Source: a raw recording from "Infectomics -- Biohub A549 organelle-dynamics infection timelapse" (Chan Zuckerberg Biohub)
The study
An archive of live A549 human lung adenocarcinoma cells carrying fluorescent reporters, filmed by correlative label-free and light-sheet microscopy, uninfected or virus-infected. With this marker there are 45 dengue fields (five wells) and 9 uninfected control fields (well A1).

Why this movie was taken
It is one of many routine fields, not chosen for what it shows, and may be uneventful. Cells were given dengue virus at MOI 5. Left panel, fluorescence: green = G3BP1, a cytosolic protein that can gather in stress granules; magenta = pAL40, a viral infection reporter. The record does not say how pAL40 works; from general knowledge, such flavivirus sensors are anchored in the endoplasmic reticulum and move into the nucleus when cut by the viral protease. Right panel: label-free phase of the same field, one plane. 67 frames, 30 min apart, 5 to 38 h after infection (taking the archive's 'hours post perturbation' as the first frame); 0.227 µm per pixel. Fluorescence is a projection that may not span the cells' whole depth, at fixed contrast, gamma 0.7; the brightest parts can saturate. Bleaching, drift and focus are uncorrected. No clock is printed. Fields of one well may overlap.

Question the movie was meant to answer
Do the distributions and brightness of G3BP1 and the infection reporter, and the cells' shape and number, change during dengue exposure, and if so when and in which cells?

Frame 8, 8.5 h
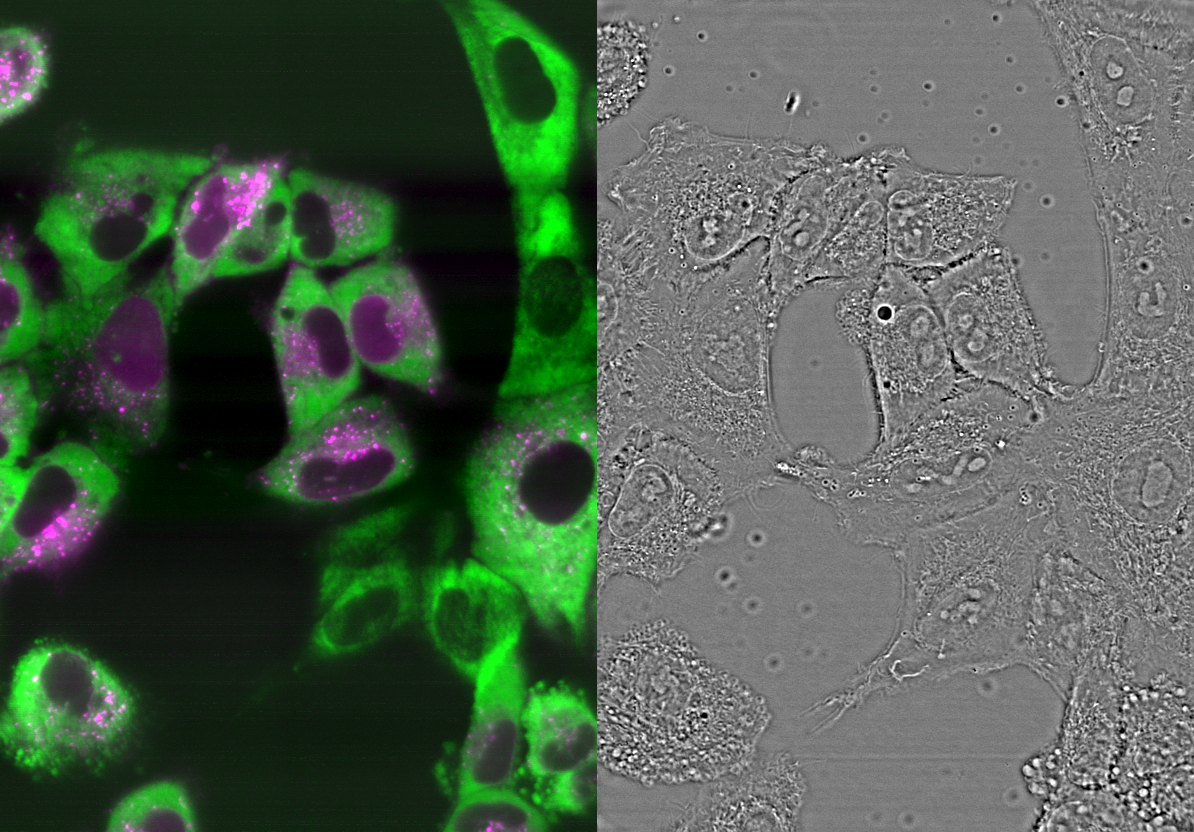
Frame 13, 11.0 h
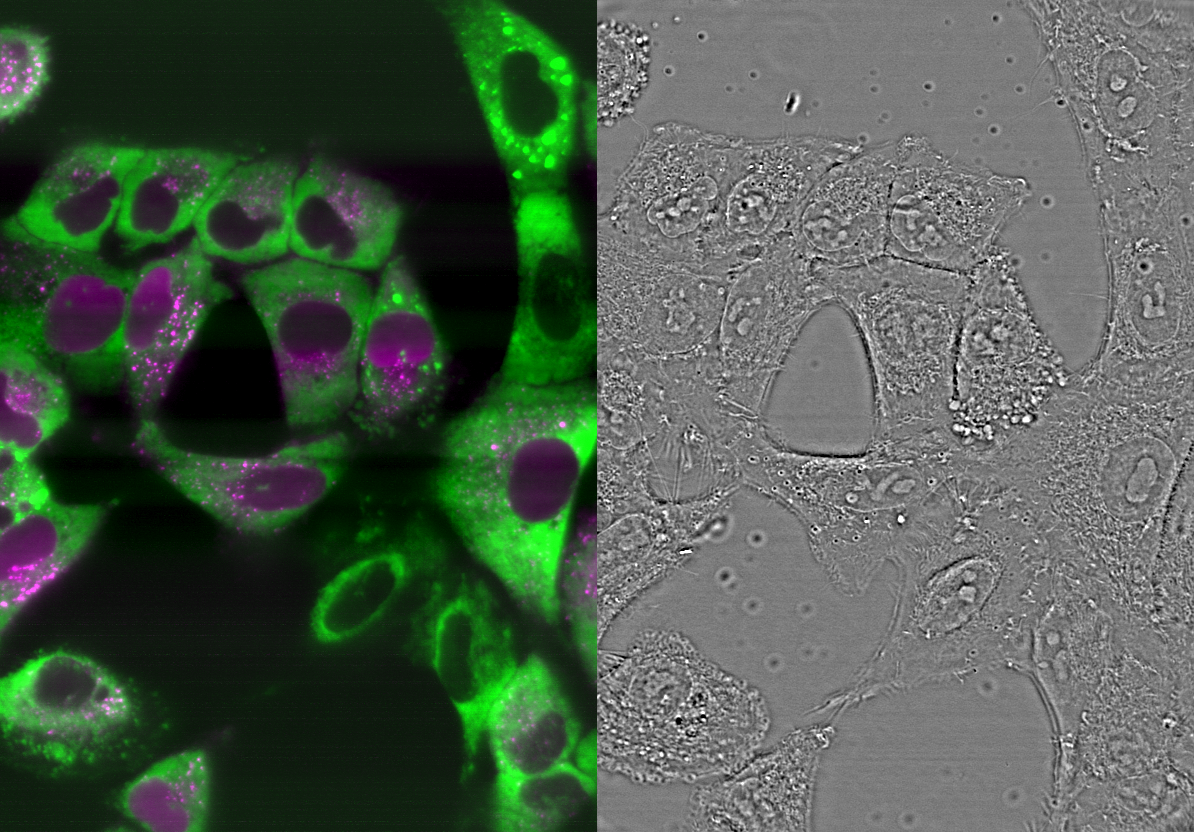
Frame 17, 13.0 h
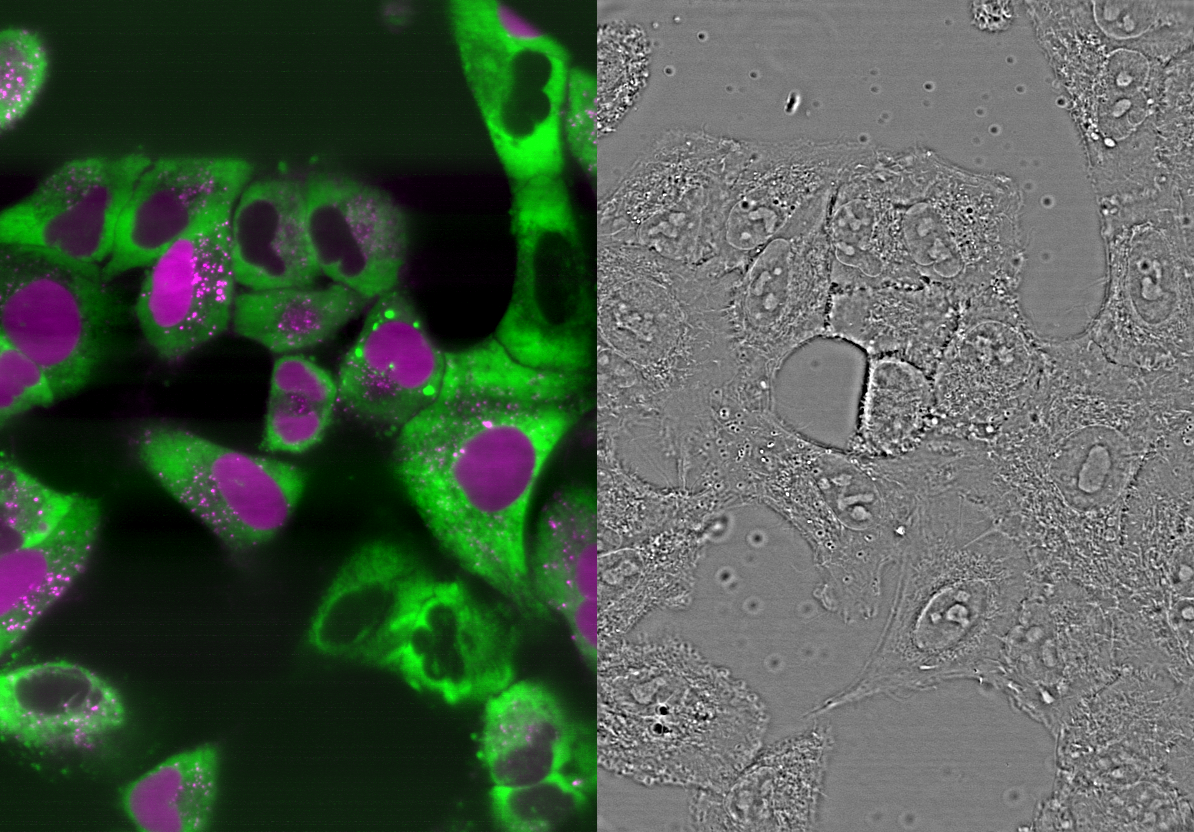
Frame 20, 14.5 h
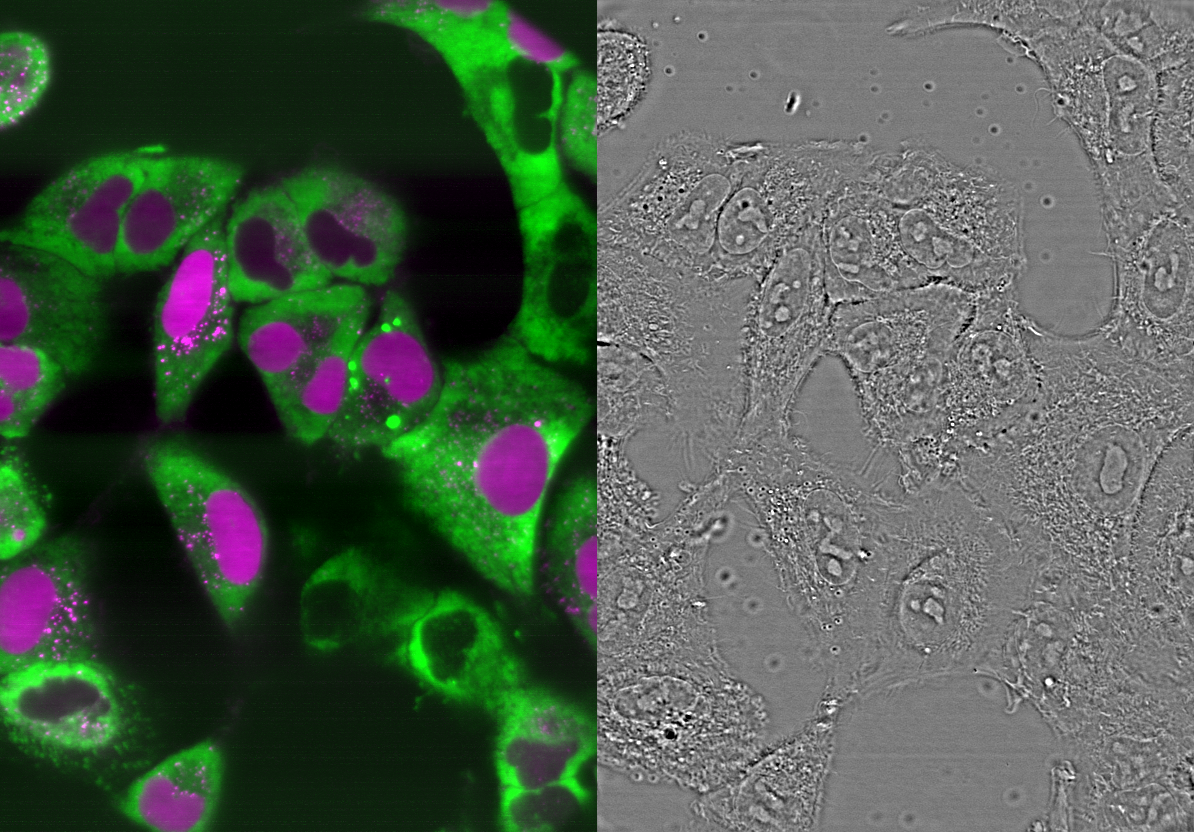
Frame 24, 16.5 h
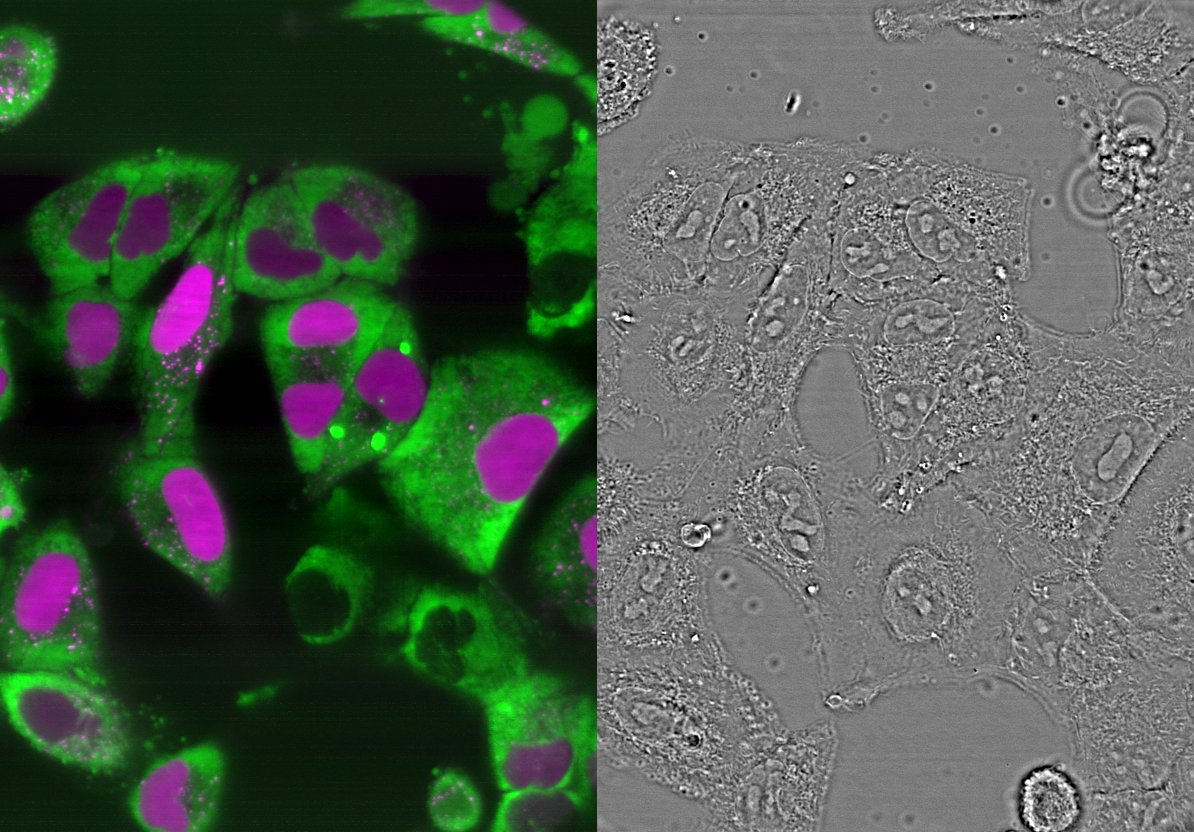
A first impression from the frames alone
An early pAL40-positive cell with persistent G3BP1 granules becomes one of the dimmest positive nuclei and outlives brighter neighbours. Frames: this nucleus is among the first to fill with pAL40 (8.5 h) and is clearly filled at 11.5-14 h. From about 18 h it looks dimmer than the binucleate and large right-hand cells beside it, which keep brightening, and it stays dim to 38 h. It is also the cell with the longest-lived G3BP1 foci (9.5 h to about 30 h, with lulls). Both brighter neighbours die (31.5 and 36.5 h), while this cell still has an intact nucleus at 38 h. Knowledge: stress granules accompany stalled translation, and dengue needs host ribosomes. Inference: long translational arrest may have limited synthesis of both reporter and viral protease, so the early signal decayed or was diluted in a controlled or abortive infection. Opposite trends in touching cells argue against bleaching alone. Nuclear flattening, growth or a changed sampled depth could also dim it. This is one cell.

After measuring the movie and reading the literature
Granule-bearing dengue cell loses its infection signal early
One dengue-exposed cell carrying stress-granule-like G3BP1 spots for most of a day lost about three quarters of its nuclear infection-reporter signal, starting while its neighbours were still brightening; a link between such spots and signal loss in other cells is weak (18 of 26 spot onsets in four fields), and its cause is untested.

What could not be tested comes first: translation, reporter turnover, viral load and signal through depth were not measured, so cause is open.

What is seen. In a dengue-exposed field, the right cell of a central pair is among the first to move the pAL40 reporter into its nucleus and, from 9.5 h, carries bright round G3BP1 foci that last, with lulls, for most of a day. At 14 h its nucleus matches its neighbours. It then fades from 0.41 to 0.19 by 22.5 h, while the large right cell goes from 0.42 to 0.57 and the upper nucleus of the binucleate cell from 0.36 to 0.63; the lower one rises to 0.49 and is back at 0.38. Area times intensity falls 65% while the nucleus shrinks, so growth is not the cause, and bleaching alone cannot send touching nuclei opposite ways.

Could the display produce it? In part. The projection may miss some of the cell, dark light-sheet bands cross these rows, and two nuclei of one apparent cytoplasm differ 1.8-fold. Against a nucleus in the same rows, the signal still halves by 20.5 h; afterwards both decline in parallel. This is one cell's early fall before a later decline shared by its neighbours.

Does it generalise? Weakly. In five dengue fields, 4 of 13 granule-rich nuclei dropped strongly, 1 of 13 intermediate and 0 of 17 granule-poor; 9 of 13 granule-rich nuclei did not. The correlation (-0.33, p 0.014) falls to -0.26 (p 0.07) without the focal cell and its contaminated neighbour, and to -0.21 (p 0.18) after adjustment; it rests largely on field A2 and is absent in B1 and A3. After granule onset, slope was below matched cells in 18 of 26 events (p 0.004). But the other cell with constant granules brightened, load and slope are unrelated before 16 h, 4 of 10 early fallers had almost no granules, and the focal cell itself brightened for 4.5 h after its granules appeared. The viewed control frames had no filled nuclei.

Meaning (inference). The reporter is host-made; its synthesis may have dropped below its turnover in some granule-bearing cells. Infection stage driving both is nearly as likely. The first reader's controlled or abortive infection is not supported: virus was not measured, bright and dim cells alike persist to 38 h, and the focal cell ends blebbed with a lobed nucleus.

Print. No paper accompanies the archive. The nearest opened paper reports host translation loss with granules suppressed in dengue; a similar sensor kept rising over 20 h. Five searches returned no single-cell link between granules and reporter decline, but they were limited. It is a modest lead for z-stacks, all 45 fields, and translation and viral-protein stains.

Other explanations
(a) Infection stage or late sickness causes both granules and reporter loss: about 30%. For: nuclei generally decline after about 24 h; spot counts rise over time in dengue but not control; the load-slope relation is absent early and grows late. Against: the matched-time, matched-fill-age onset comparison still differs.
(b) Depth, focus or light-sheet shadow as main cause: about 15%. For: banding, the 1.8-fold difference within the binucleate cell, a projection that may miss part of the cell. Against: a smooth fall over frames 19-36, mostly before the visible bands, relative to a nucleus in the same rows.
(c) Controlled or abortive infection with survival advantage (first reader): about 6%. For: dim and attached at 38 h. Against: blebbed cell; dim and bright survivors alike; no viral readout; survival not tested beyond this one cell and two neighbours.
(d) Loss of nuclear retention: about 5%. The perinuclear ring also dims (0.047 to 0.014, frames 19-36), but the lower neighbour's ring does the same (0.049 to 0.016), so this is only weak evidence against leak.
(e) Bleaching alone: about 2%. Control cellular red fell 0.112 to 0.066 over frames 1-30 but only 0.076 to 0.066 over frames 20-30, then stayed near 0.06-0.08; touching cells rose while the focal cell fell. Bleaching plus absent synthesis remains part of the main explanation.

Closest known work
Nearest: PMC5225315 (opened at matched passages). DENV represses host translation, viral translation stays efficient, and stress granules and eIF2alpha phosphorylation are suppressed. Same: a host-made reporter could fade without virus failing. Differs: Huh7 and population or fixed assays; it reports granule suppression, whereas granule-like foci form here. It also uncouples translation loss from granules, which argues against reading granules as the cause.
PMC9640912 (opened at matched passages): ER-anchored, protease-cleaved NLS reporter in live DENV-infected U2OS; translocation from about 8 h, continuing to increase over a 20 h film. Probably the same sensor principle; differs: no G3BP1 and no decliners in the passages read.
PMC13497286 (opened at matched passages): live G3BP1 granule kinetics for MHV and SFV; not dengue, no infection-reporter relation in the passages read.
Not opened: PMC6613768, PMC5531678, PMC11236161, PMC8857493, PMC12472450 (abstracts), on flaviviruses limiting granules and granule proteins promoting or restricting virus. Oscillating granules with prolonged survival in hepatitis C is recalled only; a check did not return it.
Left as new: only the single-cell pairing of granule bouts with reporter decline in live dengue-infected cells, as a weak association.

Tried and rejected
Area-based foci count and a local-median mask caught membrane edges and blebs. The replacement round-spot detector finds the visible granules at frames 20-40 but still marks blebs and edges: at its loose threshold it returns 51-98 spots per frame in the uninfected control, similar to early dengue frames. Per-cell scores used a stricter threshold (0.15), which was not run on the control. Nearest-nucleus assignment leaks between touching cells (the lower binucleate nucleus inherits focal granules). The first tracker lost cells at the frame-41 stage jump. A check ended without output after saving its segmentation; a check had nothing to print and its file loaded later; checks failed on script errors and were rerun (24, 33). Some very steep track slopes (for example B1 track 28) may be tracking errors. Brightness versus death was not quantified. Integration through depth is impossible. B3 frame 42 is empty and was skipped. Several analyses were tried after seeing the data, so p-values are indicative only.

